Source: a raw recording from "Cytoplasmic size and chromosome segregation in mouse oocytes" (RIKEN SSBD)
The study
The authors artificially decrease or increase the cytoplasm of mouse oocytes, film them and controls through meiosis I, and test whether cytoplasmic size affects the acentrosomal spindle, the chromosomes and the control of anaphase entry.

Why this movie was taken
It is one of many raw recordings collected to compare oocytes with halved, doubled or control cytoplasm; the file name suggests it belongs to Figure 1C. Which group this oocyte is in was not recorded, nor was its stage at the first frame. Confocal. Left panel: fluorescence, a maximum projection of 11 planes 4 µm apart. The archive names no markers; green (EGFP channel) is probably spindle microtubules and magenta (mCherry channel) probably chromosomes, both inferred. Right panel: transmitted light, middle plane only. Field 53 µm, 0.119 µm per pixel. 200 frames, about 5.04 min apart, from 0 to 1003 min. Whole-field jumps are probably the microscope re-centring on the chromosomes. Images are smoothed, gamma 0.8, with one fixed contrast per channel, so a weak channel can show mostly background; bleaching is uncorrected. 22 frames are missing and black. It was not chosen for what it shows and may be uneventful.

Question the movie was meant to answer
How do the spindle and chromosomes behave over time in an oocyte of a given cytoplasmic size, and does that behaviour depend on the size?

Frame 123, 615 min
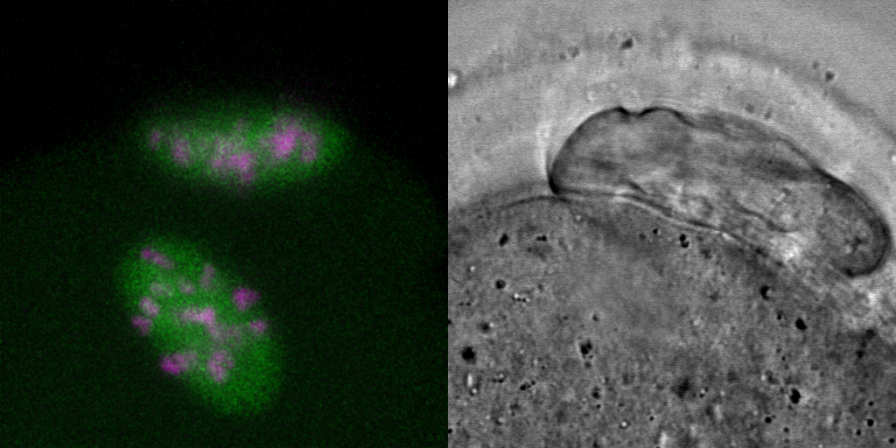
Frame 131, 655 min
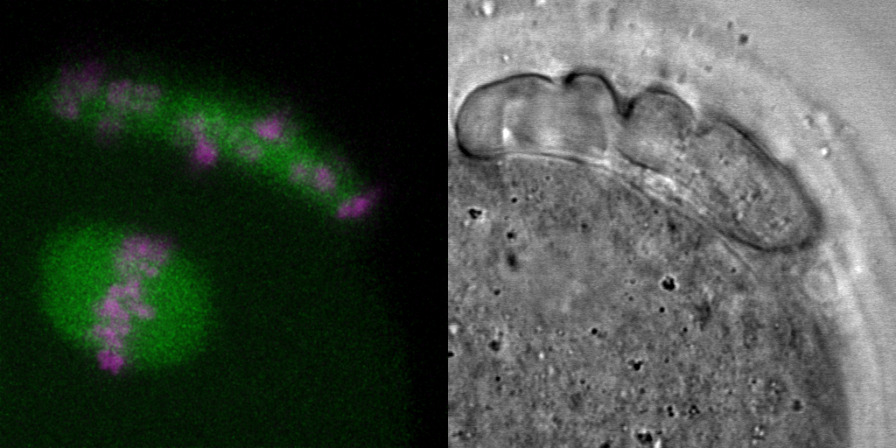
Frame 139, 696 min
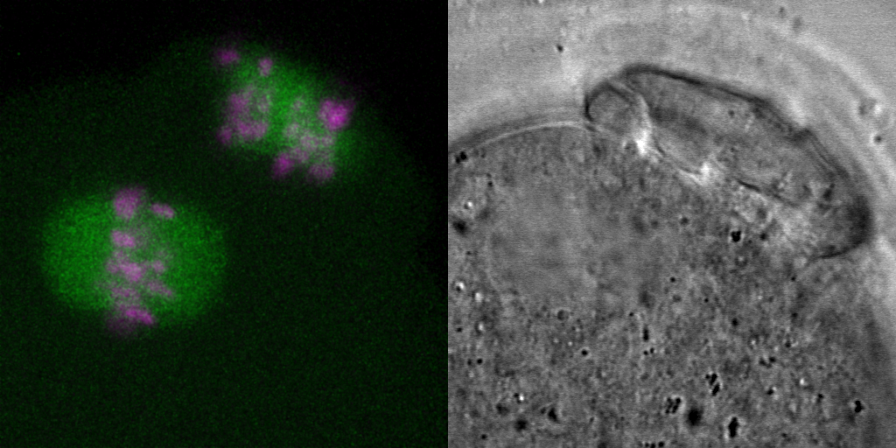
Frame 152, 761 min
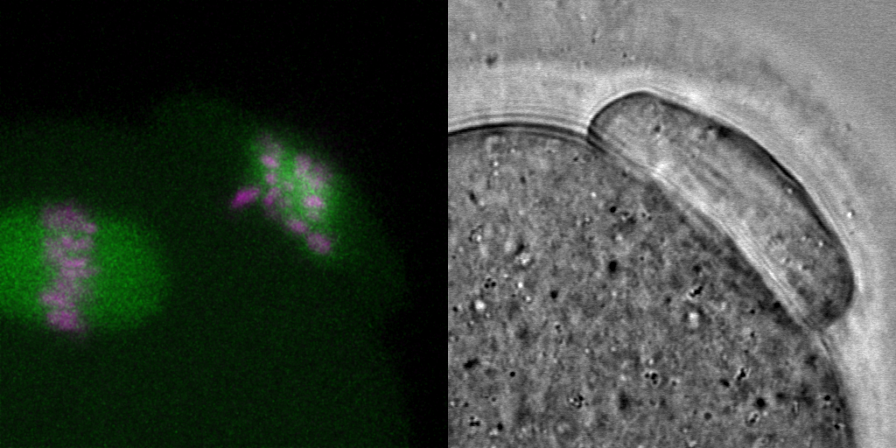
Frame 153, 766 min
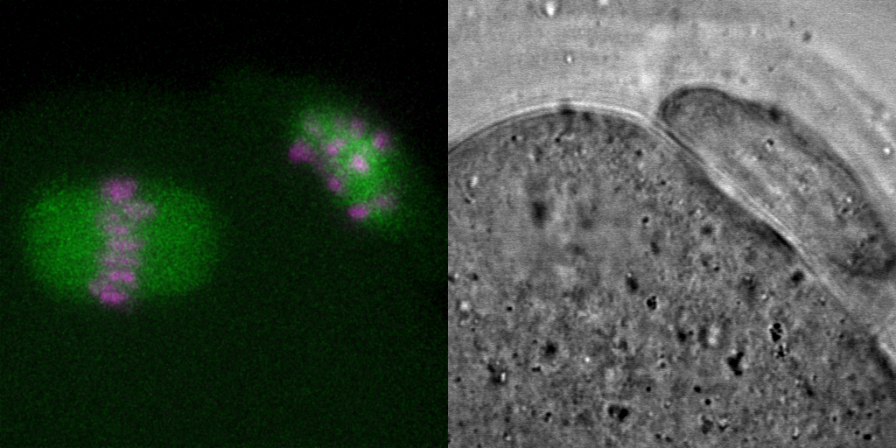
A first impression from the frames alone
Sister cells with matched chromosome sets form very different spindles, a natural size comparison within one oocyte. Seen: after division the oocyte aligns its set by about 640 min and holds a steady 22-23 by 15 µm array. The polar body's set disperses, gathers, splits and stretches, and only around 877-937 min forms a spindle-like array about 25 µm long with a central cluster, which then shortens. Inference: both cells inherited similar chromatin and cytoplasm of common origin, so volume, confinement or unequal factor partitioning may set the speed and stability of spindle assembly. This bears on the study's question, though extrusion changes more than volume.

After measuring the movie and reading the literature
Polar body spindle keeps changing length; egg's holds
In one mouse egg, the rebuilt spindle held a steady length for hours while the array in its small sister cell, the polar body, stretched and shortened repeatedly in the flat projection; the first stretch recurred in two of three other recordings, and the cause, including any effect of cell size, is untested.

What these data cannot do comes first. They cannot test whether cell volume causes the difference, because there are few polar bodies, no true volumes, and shape and confinement differ between them. They also cannot give true spindle length, because only a maximum projection is available.

What is seen is still clear. After meiosis I in L6, oocyte and polar body carry similar amounts of chromosome signal (chromosomes not counted). The oocyte aligns its set by about 640 min and keeps a spindle of 23.5 µm, standard deviation 0.8. The polar body's array averages 22 µm with a standard deviation of 7, at any of three thresholds. It goes from about 16 to 42 µm, down to 17, later to about 31, down to 14.5, and up to about 25 before ending at 18. The array is smaller than the cell, so it is not free label. The first reader's description therefore holds, with repeated stretching added.

How general is it? A first stretch to 28 µm or more occurs in two of three other movies, L9 and L13, and the collapse after it in L9 only. Later restretching is seen in one polar body, that of L6. The oocyte array also overshoots early, though less, in L6 and L9, so the first stretch is partly a feature of both daughters. The L6 polar body is also steady for about 90 min between stretches.

Could projection have made it? In part. When the array is short, its green sum and area are lower, as tilt would give. Summed chromosome signal does not change, the chromosomes visibly regroup, and a tilt of 66-72 degrees would be needed. I keep tilt as a live rival for some shortenings.

Does size explain it? The evidence goes both ways and is thin. At matched times a round L19 polar body about 26 µm across is steadier than L6's (standard deviation 1.07 against 4.14). But a smaller body beside it is nearly as steady (1.54), and the large one never finishes alignment. Shape and cortical activity fit at least as well: the L6 stretch coincides with furrows, and the L13 polar body is itself drawn out. Loss or unequal sharing of factors is untested.

The nearest paper opened, PMC12800424, concerns embryos with excess cytoplasm. The source abstract does not mention polar bodies and the full text was not available. Ten searches found no such time course, in a partial index. The next test is 3D length from the original stacks, with polar body shape and volume, in every recording that runs past extrusion.

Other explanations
1. PB cortex or shape drives length. For: furrows at 128-136 and a notch at 169 in L6, drawn-out PB in L13, steady rounded bodies in L19. Against: array shortens about 2.4-fold while the PB shortens about 1.3-fold; a notch at frame 187 has no large stretch. About 0.4 as a main or contributing cause.
2. PB lacks, loses or is unequally given spindle factors, or is starting to degenerate. For: misaligned chromosomes in all PBs seen late. Against: PB green is not lost by 1003 min. No factor was labelled: untested. About 0.35 as contributor.
3. Projection tilt or rotation. For: green sum and area fall with length, width and length scale L*W^2 is about 1800 short v 3100 long, PB depth unknown. Against: summed red unchanged, 66-72 degrees needed for the L6 collapse and 49 for L9, chromosomes visibly regroup. About 0.2 as the main cause of some shortenings; lower for the first stretch.
4. Repeated failed anaphase: groups part at 162-169 and rejoin by 172-178; chromatids not resolved. 0.1.
5. Free or degenerating label: 0.03.
Causes overlap; figures do not sum to one.

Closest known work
Nearest opened: PMC12800424 (passages). Same: asks how spindle quality depends on cytoplasm per chromosome set in mouse. Differs: embryos and mitosis; defects come with too much cytoplasm, the reverse of the direction proposed here.
- PMC3256179 (passages): cAMP makes meiosis I symmetrical. A way to vary PB size; passages seen do not compare the daughters' spindles over time.
- PMC4963123 (passages): RGS2 and beta-tubulin in the first PB, fixed. Microtubule protein in the PB, no dynamics.
- PMC8962687 (passages): large PBs after LRRK2 knockdown; PB spindle not described in passages seen.
- PMC3179692 (passages): chromosomes induce spindle formation; second PB extrusion.
- PMC7253481 (passages): meiosis II cytoplasm supports bipolarization; oocyte only.
That a first PB can hold a spindle-like array is recalled knowledge. Left as possibly new: only the time course of PB array length, with repeated stretching in 1 PB and a first stretch in 3 of 4 movies.

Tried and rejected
- Free label: rejected, array smaller than PB.
- Threshold: same result at three thresholds.
- Clipping: border-touching arrays excluded; frame 171 clipped.
- Tilt: not rejected. Green sum and area track length, red does not.
- Volume rule: not supported, both L19 bodies fairly steady.
- Withdrawn: 'all three other movies show a plate-forming oocyte'; L19's oocyte leaves the field before that.
- Oocyte groups from diameter: circle fits 71 (L6), 56.5 (L13), 62 (L9), 58 µm (L19, unstable) on partial arcs; not assigned.
- L19 frames 110-118: a neighbour's dividing spindle overlaps the PB; its 33.5 µm object at frame 114 was not used.
- Ten searches of a partial open-access index found no account of this time course.

